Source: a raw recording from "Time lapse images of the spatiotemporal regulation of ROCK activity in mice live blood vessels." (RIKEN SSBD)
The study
Subcutaneous arterioles of living mice are filmed by two-photon microscopy before and after focal laser ablation, using FRET biosensors for ROCK, ERK or PKA, or a calcium sensor in smooth muscle. Some mice received drugs.

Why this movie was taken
It is one of several PKA-sensor recordings with laser ablation; no drug is listed. One optical plane, 166 x 41 µm, 0.324 µm/pixel. Top: total sensor fluorescence (grey, structure) and second-harmonic signal (blue, collagen or striated muscle, inferred). Bottom: FRET/CFP ratio relative to baseline, blue 0.8 through green 1.05 to red 1.3 (higher = more PKA activity); dim where signal is weak, grey where a detector saturated. There are 39 frames, 5.01 s apart, 0 to 192 s. Frames 1-10 are baseline; 11-14 are black (no images). Ablation is inferred to fall in this pause, at an unrecorded moment; imaging resumes at frame 15 (72 s). The sensor is not specific to smooth muscle. The ratio is uncalibrated, unreliable in burned tissue and flowing blood, and can shift several percent with focus. Motion and focus are uncorrected. Oblique lumen streaks are probably moving blood cells.

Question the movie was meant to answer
Do the PKA sensor ratio and the vessel's shape differ before and after ablation, and if so where and when?

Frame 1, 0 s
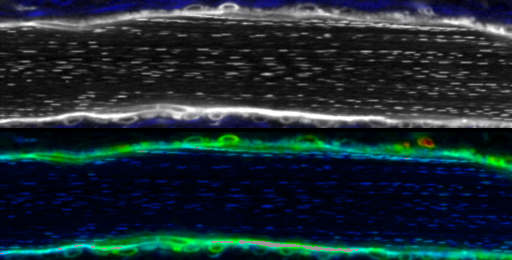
This is a living arteriole, a small resistance vessel that sets local blood flow by adjusting its diameter. Endothelium lines the lumen, and smooth muscle cells wrap around it. The rounded, dark-centred profiles bulging from the outer wall are probably these cells cut crosswise, their centres perhaps nuclei that exclude the sensor. Second-harmonic signal just outside probably marks collagen of the surrounding tissue.

In other arteries, calcium and ROCK drive smooth muscle contraction by promoting myosin phosphorylation. cAMP, raised by signals such as prostacyclin or adrenaline acting on β-receptors, activates PKA, which opposes this and favours relaxation. Focal ablation will injure the wall, and the test is whether PKA activity and vessel calibre then change, at the wound or further along.

For now the vessel is intact and open: its lumen is roughly 28 µm wide, without a local pinch, and is filled with streaks that suggest brisk flow. The wall's PKA ratio lies near its reference value, as expected in a baseline frame, with modest patchiness. One small cell outside the upper wall reads much higher; its identity is unknown, and it may be perivascular rather than muscle. Part of the lower wall is saturated, so PKA activity cannot be judged there.

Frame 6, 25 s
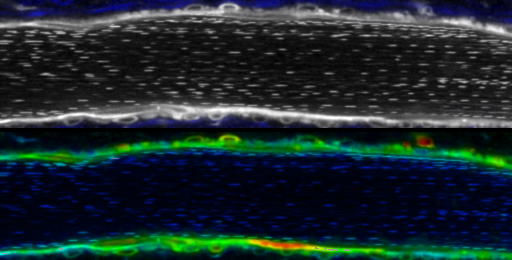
The arteriole is holding its resting tone: its lumen stays about 28 µm wide with the same contour, and the streaks suggest that blood keeps flowing. There is no sign of contraction or dilation before injury.

The PKA ratio is less steady. Along the lower wall, the stretch that was saturated becomes partly readable from about 15 s, and by 25 s it reads well above the reference value. Smaller patches of the upper wall and one rounded mural profile also rise slightly. A spontaneous local rise in cAMP could activate PKA in this way, in endothelium or muscle. However, the strongest rise appears just where saturation recedes and the wall fluorescence dims, so recovery from clipping, together with focus drift, probably explains much of it. No local widening accompanies it.

The small perivascular cell stays high, so its reading is persistent. The unwounded wall's ratio therefore already varies, and later changes must exceed this drift to be credited to ablation.

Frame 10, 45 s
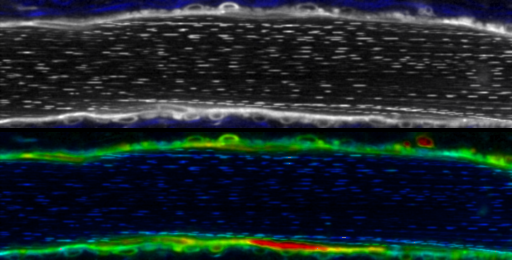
The arteriole still holds its tone at the end of the baseline: its lumen stays about 28 µm wide, and changing streaks suggest continued flow. The lower-wall PKA ratio keeps climbing, however. The high stretch near mid-vessel strengthens unevenly and by 45 s has a core roughly 25 µm long, with a weaker extension along the wall.

This core is thin and runs with the flow, as endothelial cells do, whereas smooth muscle wraps around the vessel and the rounded mural profiles beneath it remain lower. The signal may therefore be mostly endothelial. Shear stress can act through endothelial PKA in other systems (PMC6562810), but nothing here identifies a trigger. Saturation is almost gone from 25 s while the core rises further, so recovery from clipping cannot be the whole explanation. Focus drift or slow bleaching remains possible, because the stretch keeps dimming and the wall as a whole has crept up by roughly 5% since the start.

The perivascular cell stays high throughout. After ablation, PKA changes must be judged against a baseline that was already rising.

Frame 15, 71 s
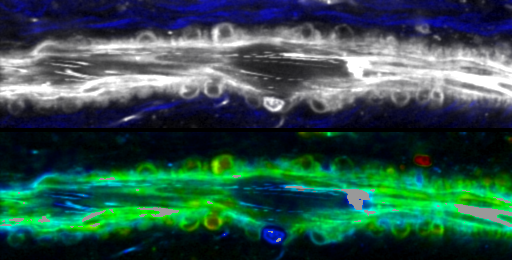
The arteriole has gone into strong vasospasm. During the unseen pause, its outer width fell from roughly 37 to 22 µm, and the lumen shrank to narrow channels. Inward movement of the perivascular cell, wall thickening and lengthwise folds of the inner wall point to real contraction, though focus may also have shifted. Smooth muscle has probably shortened around a lining that cannot shrink and so buckles; the mural profiles now bulge more.

A pocket about 15 µm wide remains mid-vessel, facing a very bright, low-ratio body in the lower wall. This is probably the burn, where killed muscle could no longer contract while its neighbours did. The saturated mass at the pocket's far end could be clot or damaged tissue. Fewer, more oblique streaks suggest slower flow.

Most of the wall reads near or slightly above reference. The baseline hot stretch is gone; the burn lies at about its place along the vessel, so that wall may have been destroyed, or it left the plane. Constriction thus occurs without a clear wall-wide PKA fall. Injury-triggered calcium and ROCK are likely drivers, unmeasured here.

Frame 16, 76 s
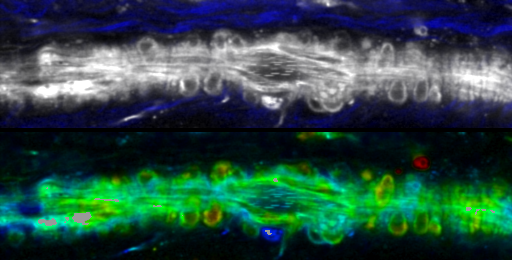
The arteriole remains in spasm and may have tightened a little further. The open pocket has shrunk from about 36 to 18 µm long and from 15 to 9 µm wide, and the lumen on both sides gives way to folded wall. The outer width falls by roughly 2-3 µm over much of the vessel, and the collagen on its two sides draws together by about 1 µm, so some true contraction is likely. However, crosswise bands, probably smooth muscle seen face-on, now cross the vessel on one side. The plane therefore also grazes the wall, as focus drift or buckling of the vessel would produce, and the two effects cannot be separated.

Short streaks in the pocket suggest blood cells still move there. The saturated mass at its far end is gone from view, so it was either carried off or left the plane.

The burn candidate still reads low, and clustered mural profiles beside it stay near or below reference. Several other profiles read modestly high, one already so at 71 s. PKA thus looks patchy, with no wall-wide fall accompanying the spasm.

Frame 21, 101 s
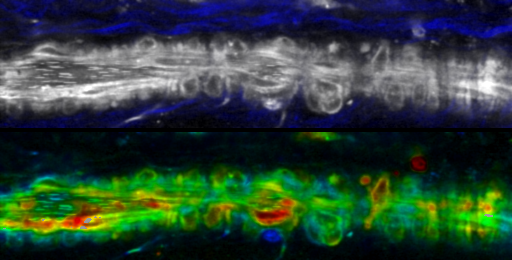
The arteriole's inner wall now shows a growing PKA rise while the vessel begins to open unevenly. By 81 s a thin crescent between the shrinking pocket and the burn candidate reads about 10% above reference, and so do lengthwise strands about 55 µm away along one arm. Both climb almost in parallel and turn high by 96-101 s, so the rise is not simply spreading outward from the wound. The strands run with the flow, while most mural profiles stay near reference, so endothelium is the likelier source, though not proven. Prostaglandins, which spread PKA activation between cells in mouse epidermis (PMC10945702), adenosine from injured cells or shear in the narrowed channel could raise cAMP there; none is measured.

From 96 s, that same arm reveals a streak-filled lumen, about 8 µm wide by 101 s, so blood probably passes there. Its outer width grows by about 3 µm while the opposite arm hardly changes, so local relaxation or refilling is likely, alongside a plane shift into the lumen. Refocusing could also expose lining that already read high, but the crescent's gradual rise in a nearly fixed place favours a real component. The burn candidate dims until 96 s and stays low, and the middle remains narrow.

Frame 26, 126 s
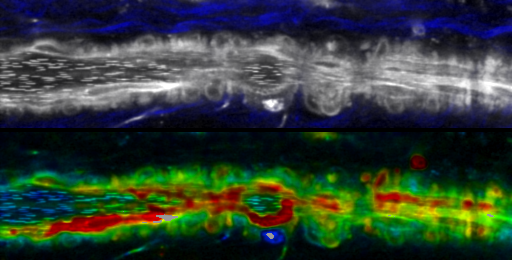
The arteriole's lining now shows a widespread PKA rise, while its outer wall stays constricted and widens only slightly. The crescent beside the burn candidate strengthens and, with an upper arc, nearly encircles the pocket by 126 s. One arm gains a continuous high band along its lower inner wall; the folded stretch linking it to the pocket climbs gradually and turns high by 116-126 s, as do strands in the opposite arm by 121-126 s. Several sites rise in parallel, so this is not a simple wave from the wound.

Most mural profiles remain near reference, strengthening the endothelial reading. In the arm with the band, the lumen widens quickly to about 12 µm by 111 s and then holds as the band intensifies, so refocusing alone is a poor explanation there. In the other arm, lengthwise strands replace crosswise bands, so plane change probably contributes.

Denser streaks suggest recovering flow in the first arm, and shear could be raising endothelial cAMP there. The opposite arm's lining rises while hardly any streaks are visible in it, so flow in view does not explain every site. The outer width grows by roughly 1-3 µm, so slight muscle relaxation is possible but unproven. The burn candidate brightens again and partly saturates, making its low ratio unreliable.

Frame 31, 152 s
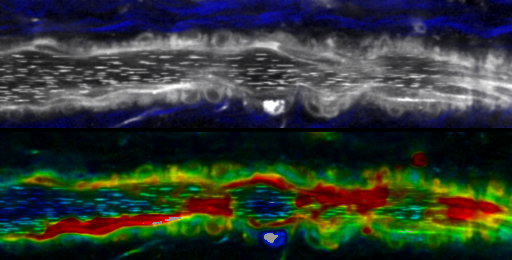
The arteriole's blood channel is becoming nearly continuous again. The mid-vessel pocket grows from about 8 to 14 µm wide and merges with the open arm by 136-141 s, while streaks reach the opposite arm from about 136 s and become clear by 147-152 s. Lumen thus appears progressively beyond the pocket, probably as the folded lining spreads apart. The opposite arm's outer width also grows by about 2-5 µm, both of its walls moving outward, whereas the first arm gains about 1 µm or less. Local relaxation or refilling by returning pressure is therefore likely in the opposite arm, and a shift toward the vessel's axis could add to the apparent opening.

High PKA signal now forms broad, sharp-edged patches between the open segments, as endothelial cells seen face-on would. The high strand in the opposite arm breaks up where lumen appears, so its lining probably left the plane rather than losing PKA activity. The arc opposite the burn candidate intensifies, whereas the crescent beside it thins, perhaps stretched or out of focus. Most mural profiles stay near or slightly above reference, so any relaxation lacks an obvious muscle PKA rise.

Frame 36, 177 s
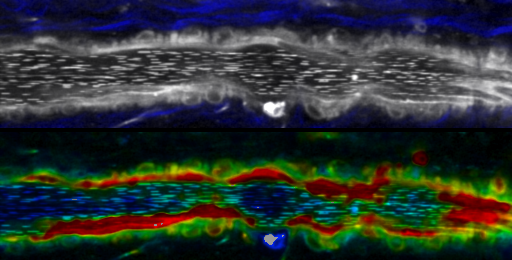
The arteriole regains a continuous blood channel past the wound while its lining keeps a high PKA reading. From 157 to 172 s, the patches bridging the lumen on both sides of the pocket thin, split and retreat to the walls. By 177 s blood-cell streaks run through the former gaps, and strong bands line most of both inner walls; only the far end of the opposite arm stays folded, with few streaks. This supports the earlier reading that the patches were endothelium seen face-on, now seen edge-on as the folds spread or the plane nears the axis.

The outer width grows by another 1-3 µm, most in the opposite arm, and is now several micrometres above its narrowest value near 81 s. Collagen on the two sides has also moved apart by nearly 2 µm with its texture unchanged, so the spasm is probably partly relieved rather than merely seen in a different plane. The upper lining of the more open arm rises gradually, and the lower lining of the opposite arm turns high by 172-177 s, so the endothelial rise may still be spreading. The outer wall reads only slightly above reference, a small creep like that at baseline. Beside the burn candidate the crescent breaks up intermittently, perhaps from damaged lining or focus drift.

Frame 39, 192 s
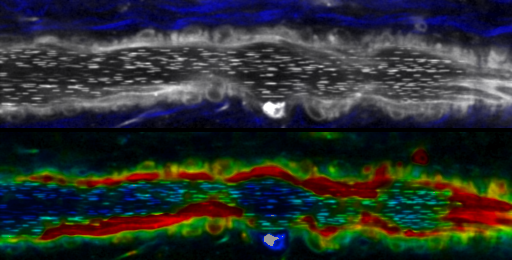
The arteriole ends the recording still constricted but perfused, with its lining's PKA ratio high on both sides of the wound. The lumen is about 13-18 µm wide over most of its length and about 10 µm at the folded waists flanking the pocket, against 28 µm at baseline. The outer width, about 21-27 µm, exceeds that at 71 s by a few micrometres, although the plane cut both lumen and burn then too. Partial relaxation, or refilling by returning pressure, is therefore likely. A high-ratio flap reaches into the lumen beside the pocket at 182 s and recedes by 192 s, probably folded lining moving through the plane.

Opposite the burn candidate, the high band parts from its neighbour at 182-187 s and rejoins it by 192 s. Facing the burn, the gap in the lower band fluctuates but ends wider, about 15 µm with a thin remnant across it, and wall fluorescence there is weak. Lost or damaged endothelium is possible, as is poor focus.

Overall, constriction came first and the inner-wall PKA rise followed over tens of seconds, while most mural profiles stayed near or slightly above reference. This fits a delayed endothelial response, perhaps to injury mediators or shear, but not a PKA fall driving the spasm. In another ablation recording of this dataset the inner wall also rises while blood cells barely move, so strong flow seems unnecessary. The earlier baseline rise and focus drift limit certainty.

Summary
An arteriole sets local blood flow through the tone of the smooth muscle around its endothelium. In other vessels, calcium and ROCK favour contraction, while cAMP and PKA favour relaxation. From 0 to 45 s this vessel was open, with a steady lumen of about 28 µm, although PKA ratio climbed along one stretch of lower wall.

During the unseen 45-71 s pause, which probably included ablation, it went into spasm. Its outer width fell from about 37 to 22 µm, the lining folded, and a pocket stayed open beside the probable burn. From about 81 s PKA ratio rose next to that pocket and, almost in parallel, along one arm about 55 µm away, then along the inner wall elsewhere through 126 s. From about 136 to 177 s the channel became continuous past the wound and blood cells streamed through. At 192 s the lumen was 13-18 µm wide over most of its length, about 10 µm at folded waists, and both inner walls read high. The outer width had recovered by several micrometres from its narrowest, and the collagen on the two sides had moved apart. Partial relaxation or refilling is therefore likely, alongside unfolding lining and some plane shift.

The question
The movie answers it partly. Shape clearly differs: the open vessel at 0-45 s is strongly constricted at 71 s, reopens in part, and remains narrower than baseline at 192 s. PKA ratio also differs, but later and mainly along the inner wall: near or slightly above reference over most of the wall at 71 s, locally high by 101 s, extensive from about 126 s onward. Most mural profiles stay near or slightly above reference, so no wall-wide PKA fall accompanies the spasm. The small upward creep of the outer wall resembles the drift already present at baseline. The unseen ablation, that rising baseline, focus changes and the lack of an unablated control prevent exact timing or proof of cause. The burn's low ratio is unreliable.

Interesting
1. The lining's PKA ratio rises at several sites, including far from the burn, while most muscle-like profiles change little. Injury mediators such as prostaglandins, or shear, could be responsible. In another ablation recording of this dataset the inner wall rises strongly while blood cells barely move, so high shear seems unnecessary; in two others the rise is patchier or weak. I am moderately sure of the location and unsure of the trigger. Endothelium-restricted sensors imaged in z-stacks, with cyclooxygenase or adenosine-receptor blockers and controlled flow, would test this.

2. The wall beside the burn constricts less at 71 s, and the high-ratio lower lining facing it has a gap near 15 µm by 192 s. Killed muscle may leave a slack segment, with endothelium lost above it. My confidence is low to moderate. Viability dye, endothelial junction labelling and later imaging could show this.

3. A thin lower-wall stretch turns high before ablation, by 45 s, at about the place along the vessel where the burn later lies. It could be a spontaneous endothelial cAMP rise or a response to imaging light. It keeps rising after saturation has nearly vanished, but the whole wall creeps up as it dims, as in other recordings of the set, so drift or bleaching makes my confidence low. Longer unablated recordings at several laser powers, without saturation and with a PKA-insensitive sensor, would separate these.

